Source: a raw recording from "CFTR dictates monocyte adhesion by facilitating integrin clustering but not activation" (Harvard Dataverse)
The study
The authors study how the channel CFTR, mutated in cystic fibrosis, affects integrin-dependent monocyte adhesion. Flow-chamber recordings were made on three days, with or without the chemokine CCL2 and with 0, 10 or 50 uM CFTR inhibitor.

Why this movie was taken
It is one field of many, collected to compare conditions, and was not chosen for what it shows. Here CCL2 is present with 50 uM inhibitor (compound and timing not recorded); no addition during filming is recorded. Monocyte source is not recorded (human blood monocytes elsewhere in the study). The paper describes a coating of P-selectin and ICAM-1. Shear stress and time since perfusion began are unknown; flow runs right to left (inferred from motion). Single greyscale panel, transmitted light with DIC-like relief; nothing is fluorescent, so integrin clustering and activation cannot be seen. Dark bands at top or bottom, where present, appear to be channel walls. 512 x 512 px, about 0.97 um per pixel (inferred); 30 raw frames, 0.1 s apart (inferred), 0 to 2.9 s, without registration or shading correction. 'Adherence' names the assay, not each cell's behaviour. Density differs between fields.

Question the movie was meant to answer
With CCL2 and 50 uM CFTR inhibitor, which monocytes stay in place and which move under flow over about 3 s?

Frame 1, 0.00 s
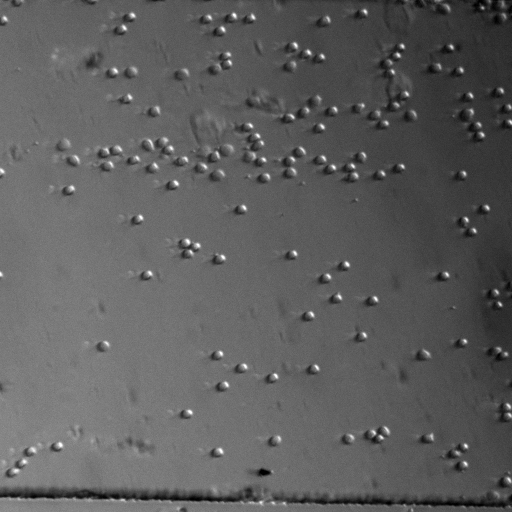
Monocytes lie in a flow chamber that imitates an inflamed vessel wall, where a cell must grip against drag to stop. According to the paper, the coating is P-selectin and ICAM-1. In other work, P-selectin captures PSGL-1 on the monocyte through fast, short-lived bonds that support rolling. CCL2, acting through its receptor CCR2, then triggers inside-out signalling that activates beta2 integrins such as LFA-1 and gathers them into clusters, and their bonds to ICAM-1 turn rolling into arrest. Monocytes lacking CFTR are reported to have a defect in integrin clustering rather than activation, enough to weaken adhesion (PMC13685610), so the experiment asks how well cells hold when CCL2 is present but CFTR is inhibited.

At this instant, roughly a hundred or more monocytes are at or near the surface, enough for many individual comparisons. Most are compact and round, about 12 µm across, with no obvious spreading or crawling shape, as expected of rolling or recently arrested cells. Many sit alone, while others touch in pairs or small groups, perhaps because captured cells snag followers or slow the flow locally. A few look broader and softer, and may be flatter or simply out of focus. One frame cannot separate firm arrest from slow rolling; displacement along the flow will.

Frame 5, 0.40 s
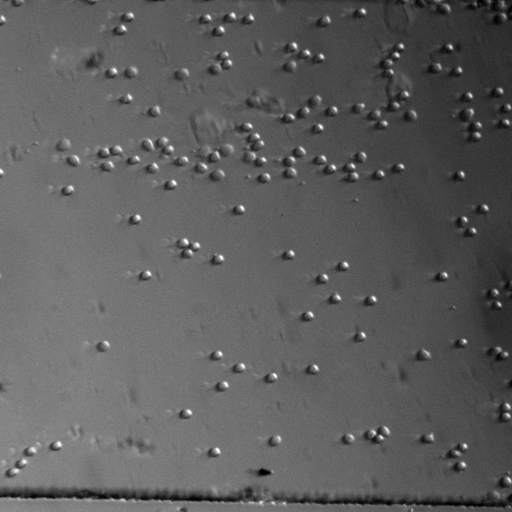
The monocytes are held with different strengths. Many do not move measurably over 0.4 s, especially in the crowded band across the upper half, while many isolated round cells creep downstream, most by about 0.5-3 µm, or several micrometres per second. Small fixed marks on the surface do not move, so this is cell motion. Freely carried cells would normally travel much faster, so the creepers are probably rolling on P-selectin bonds that break at the rear as new ones form at the front. A creeper just below mid-field carries a small surface knob that shifts slightly downstream across it as it advances about 1.4 µm, a first hint of turning.

Movement can be jerky: in the upper field near the upstream edge, the lower cell of a touching pair moves under 1 µm in the first 0.2 s, then slips about 3 µm in the next 0.2 s, while its partner does not move. That would fit a few bonds failing together.

Several broader, softer cells stay still, which favours firm attachment, probably through integrins. Poor integrin clustering under CFTR inhibition could leave creepers without arrest, but their slowness does not show it: monocytes given neither CCL2 nor inhibitor also roll at a few micrometres per second in other fields of the study.

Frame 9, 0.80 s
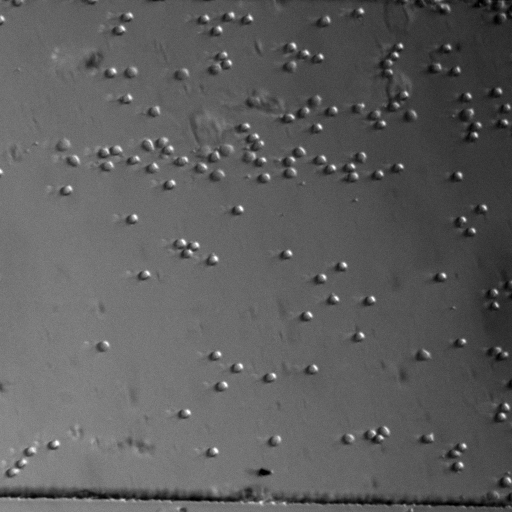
The monocytes keep the same split between holding and rolling. No creeping cell visibly breaks free into the stream, so bonds are still being replaced about as fast as they break. Most of the crowded band and a few isolated round cells show no clear movement, so being round does not by itself mean rolling.

The fastest clear mover is a single cell just upstream of a three-cell cluster. It advances about 5 µm, more of it in the second half of the interval, as if its load-bearing bonds became fewer or shorter-lived. In the cluster, one cell creeps about 2-3 µm while its two neighbours move 1 µm or less. In the lower field at the upstream edge, the lower cell of another touching pair slides about 4 µm while its partner moves about 1 µm. Touching therefore does not make cells move together; each cell's own bonds to the coating probably set its speed. Uneven integrin activation or clustering could explain this, but so could differences in selectin bonds or local ligand density.

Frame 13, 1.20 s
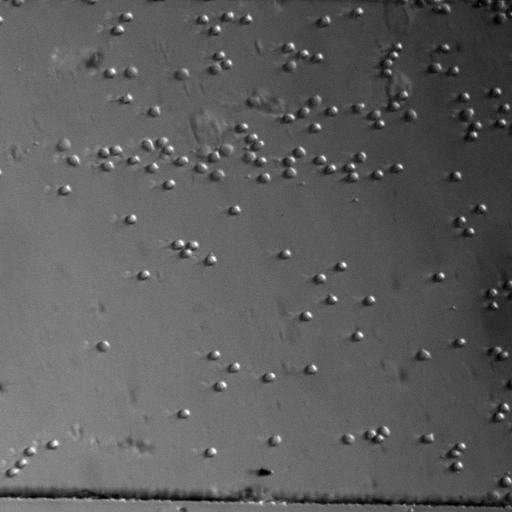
Rolling is changing speed within single monocytes, as expected when only a few bonds carry the load. The fast mover just upstream of the three-cell cluster has braked: it advances about 2 µm, half of that in the first 0.1 s, then creeps at about 3 µm/s. Probably new bonds formed at its contact, or a longer-lived bond took the strain. It has slowed to an ordinary rolling pace; integrin-mediated arrest would require it to stay put. The creeper with a surface knob just below mid-field moves about 1.6 µm while the knob passes farther downstream across it, which supports turning, and so rolling, over plain sliding.

Other cells move more steadily. The isolated cells above and below the middle of the field creep about 1-3 µm, which suggests bond loss and replacement are nearly balanced beneath them. The round cell downstream of and just below the cluster slows to about 0.4 µm, so a near-still cell need not be an arrested one. The small group near the lower wall and most of the crowded band do not move. No tracked cell visibly detaches. CCL2 with the inhibitor therefore leaves some cells holding firmly, but whether CFTR inhibition keeps the others rolling needs the untreated fields.

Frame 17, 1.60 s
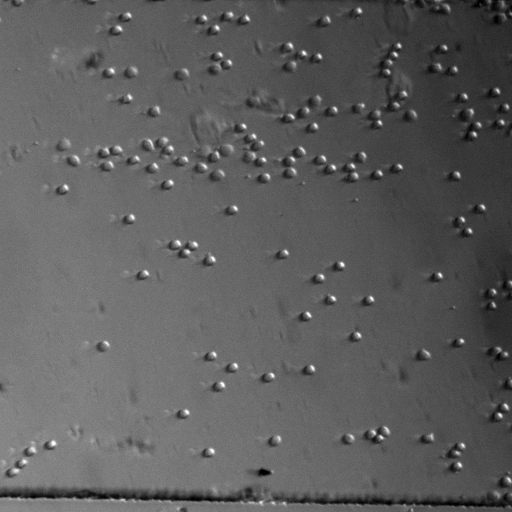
The monocytes still roll in slow creeps broken by sudden slips, as expected when a few short-lived bonds share the drag. In the lower half, the most downstream cell of a loose group of four creeps under 1 µm in 0.2 s, then slips about 2.5 µm in the next 0.2 s, drifting slightly sideways. Probably a bond holding its upstream side let go and the cell swung onto others, since it stays at the surface. By contrast, the isolated cell above the middle creeps about 2.5 µm more evenly.

The cell that braked upstream of the three-cell cluster advances only about 0.6 µm. Its slowdown has therefore lasted some 0.7 s, longer than a single frame-to-frame pause, but slow creep is not yet arrest. Within the cluster, the leading cell moves about 3 µm and its neighbours 1-2 µm, so they begin to separate; contact between cells is too weak to hold it back.

Most of the crowded band holds, and no tracked cell detaches. The field remains mixed, with no sign yet of creepers converting broadly to firm adhesion.

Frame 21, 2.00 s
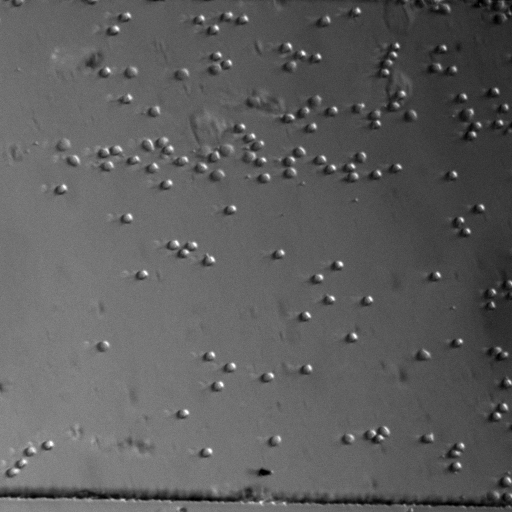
The monocytes are still sorted by their own grip on the coating, and neighbours in nearly the same flow differ sharply. In the upper field, a round cell creeps about 4 µm while the broader cell just upstream of it stays still. Near the lower wall, the rearmost of a file of four closes about 2.5 µm on three cells that do not move. Flow alone cannot explain these contrasts; bond number, integrin state or local ligand probably does.

The isolated cell at mid-field is now among the fastest, moving about 4 µm, most of it in the first 0.2-0.3 s. Another, in the lower half, advances nearly as far but evenly, at about 1 µm per 0.1 s for most of the interval, leaving behind a fixed surface mark. Both remain at the surface, as expected if bonds keep being replaced.

The braked cell near the three-cell cluster creeps only about 0.6 µm. Its slow state now exceeds 1 s, so stronger adhesion is plausible, but arrest is not yet shown. Most of the crowded band holds.

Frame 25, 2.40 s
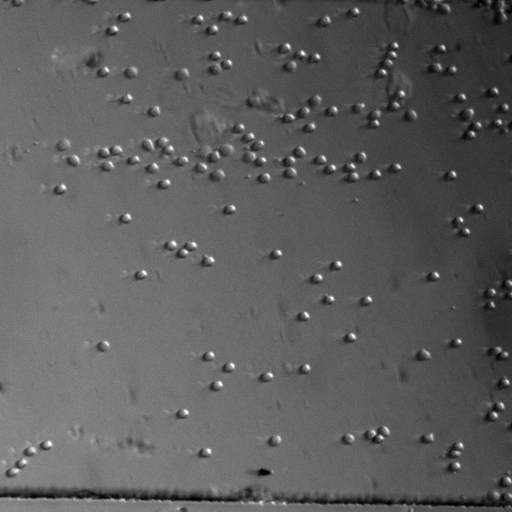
Slips ease and pass from cell to cell, as expected when a rolling monocyte briefly loses bonds and then regains them. The mid-field cell slows from about 4 to 2.7 µm in 0.4 s, though it is still among the faster movers. In the upper field, the lowest cell of a short column slips about 3 µm while the one touching above it stays put.

In the lower field at the upstream edge, both cells of the touching pair now slide about 3 µm. The upper one had crept less than 1 µm in each earlier interval, so its grip has probably weakened; alternatively, its neighbour may be pulling it, since the two speed up within about 0.1 s of each other.

The braked cell near the three-cell cluster still creeps about 1 µm after about 1.5 s, which fits slow rolling better than completed arrest. By contrast, an angular cell in the lower half and the small group near the lower wall remain fixed, consistent with firmer adhesion. No tracked cell detaches.

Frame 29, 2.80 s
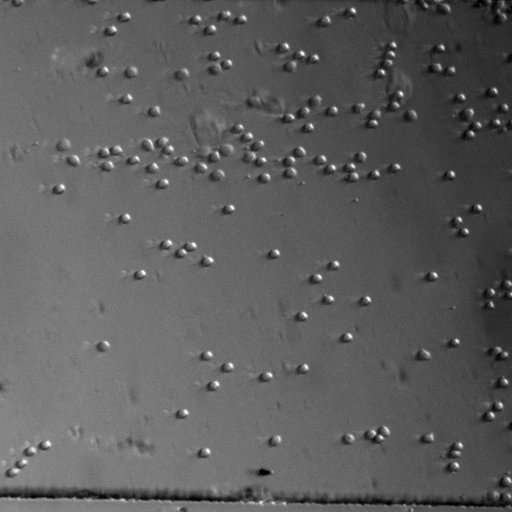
The monocytes still roll by brief slips, and a cell that loses its hold is soon caught again. The leading cell of the three-cell cluster slips about 3 µm in the first 0.1 s, then creeps to a total of about 4-5 µm. Probably a load-bearing bond broke and other bonds took the strain. Its neighbours advance only about 0.5-1.5 µm, so it keeps pulling away.

The lower cell of the upstream-edge pair slides about 3 µm, while its partner slows to about 1 µm. This weakens the idea that the lower cell was dragging it and favours separate grips. Other isolated cells in the lower half move 3-4 µm more evenly.

The braked cell still creeps about 1 µm, so it has not shown arrest. The angular cell, the group near the lower wall and most of the crowded band hold. No tracked cell detaches: CCL2 with inhibitor permits both firm holding and rolling here, but the inhibitor's contribution needs control fields.

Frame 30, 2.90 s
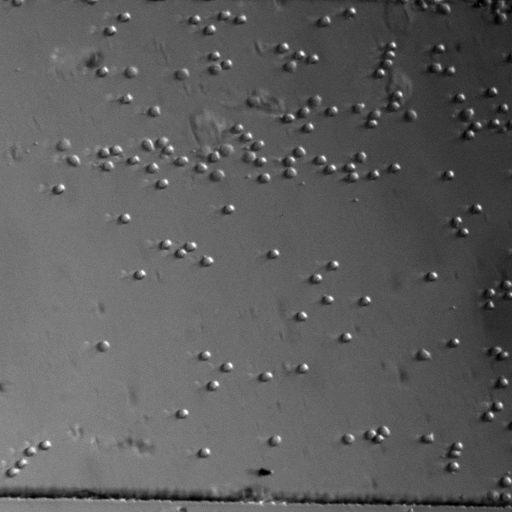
The monocytes end the recording as they began, each moving only when its own bonds give way. In this last 0.1 s, the most downstream cell of the loose group in the lower half jumps about 2 µm, while the others in that group move about 0.5 µm or less. Its momentary speed is near 20 µm/s, yet it stays at the surface. Probably a load-bearing bond failed and the remaining or new bonds kept the cell captured.

The leading cell of the three-cell cluster and the braked cell upstream move by no more than about half a micrometre. That is too little in one frame interval to separate slow creep from a pause. The angular cell, the group near the lower wall and most of the crowded band hold.

Over 2.9 s, then, CCL2 with the inhibitor leaves some cells firmly held and others creeping, with no tracked detachment. Stationary cells are good candidates for integrin-mediated arrest, but 3 s is too short to prove it, and only matched fields can reveal CFTR's contribution.

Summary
On this coating, a monocyte moves while short-lived bonds, probably P-selectin with PSGL-1, break and reform. It stops when stronger bonds, probably beta2 integrins with ICAM-1, carry the drag. The bonds themselves are not visible. From 0.00 to 2.90 s the population stayed split into two clear classes of similar size. Most of the crowded band, the small group near the lower wall, an angular cell and some isolated round cells moved less than about 0.3 µm, while the creepers covered about 4-18 µm, mostly at 2-4.5 µm/s. Freely carried cells would normally travel much faster, and surface knobs shifting across two creepers favour rolling over sliding.

Speeds changed within single cells, but creepers rarely halted. The cell upstream of the three-cell cluster moved about 6-7 µm by 0.80 s, then only about 5-6 µm in the remaining 2.1 s. The mid-field cell covered about 18 µm, fastest near 1.7 s, and the cluster's leading cell moved about 18 µm, separating from its neighbours. Slips such as that at 2.90 s ended without visible detachment, so bonds were replaced quickly enough to keep cells captured.

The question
The movie answers the descriptive question clearly for well-resolved cells. Comparing 0.00 with 2.90 s, most of the core of the crowded band, the group near the lower wall, the front three cells of the file beside that wall, the angular cell and several broad cells stay in place. Most isolated round cells in the middle and lower field move downstream, as do some at the band's margins; 0.80, 1.60 and 2.40 s confirm this. No cell followed throughout falls between the classes, and none passes from rolling to lasting arrest. Whether holding persists as integrin arrest is answered only partly, because 3 s is short. For comparison, nearly all cells roll in two fields without CCL2 or inhibitor, about nine in ten hold in one field with CCL2 alone, and the held share in three fields with 50 µM inhibitor ranges from about half to nine in ten. CCL2 therefore seems to promote holding; whether CFTR inhibition reduces it cannot be settled from so few, variable fields. Other work ties CFTR to integrin clustering rather than activation (PMC13685610), which is not visible here.

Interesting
First, broader, softer or angular cells nearly all hold, while creepers are mostly compact. Holding cells may have begun to flatten, or may be another cell type or activation state. The association is fairly clear, its cause uncertain, and focus may contribute. Interference reflection imaging of contact area plus CD14/CD16 staining would test it.

Second, some creepers change pace over seconds. One cell below the loose group of four slows from about 2 µm in the first 0.8 s to almost none in the last 0.5 s, while an isolated cell upstream of that group speeds up. Slowing could be progressive integrin engagement; chance bond turnover is equally possible. Minute-long tracking with LFA-1 or Mac-1 blockade, or with reporters of integrin activation and clustering, could separate them.

Third, holding cells concentrate in a band along the flow. Similar bands appear in the other CCL2 fields examined but not in the two without it, so an uneven chemokine-rich strip is a candidate alongside secondary capture and local shelter. The pattern is clear, the cause unknown. Staining the coating, reversing the flow and blocking PSGL-1/L-selectin contacts between cells would help.

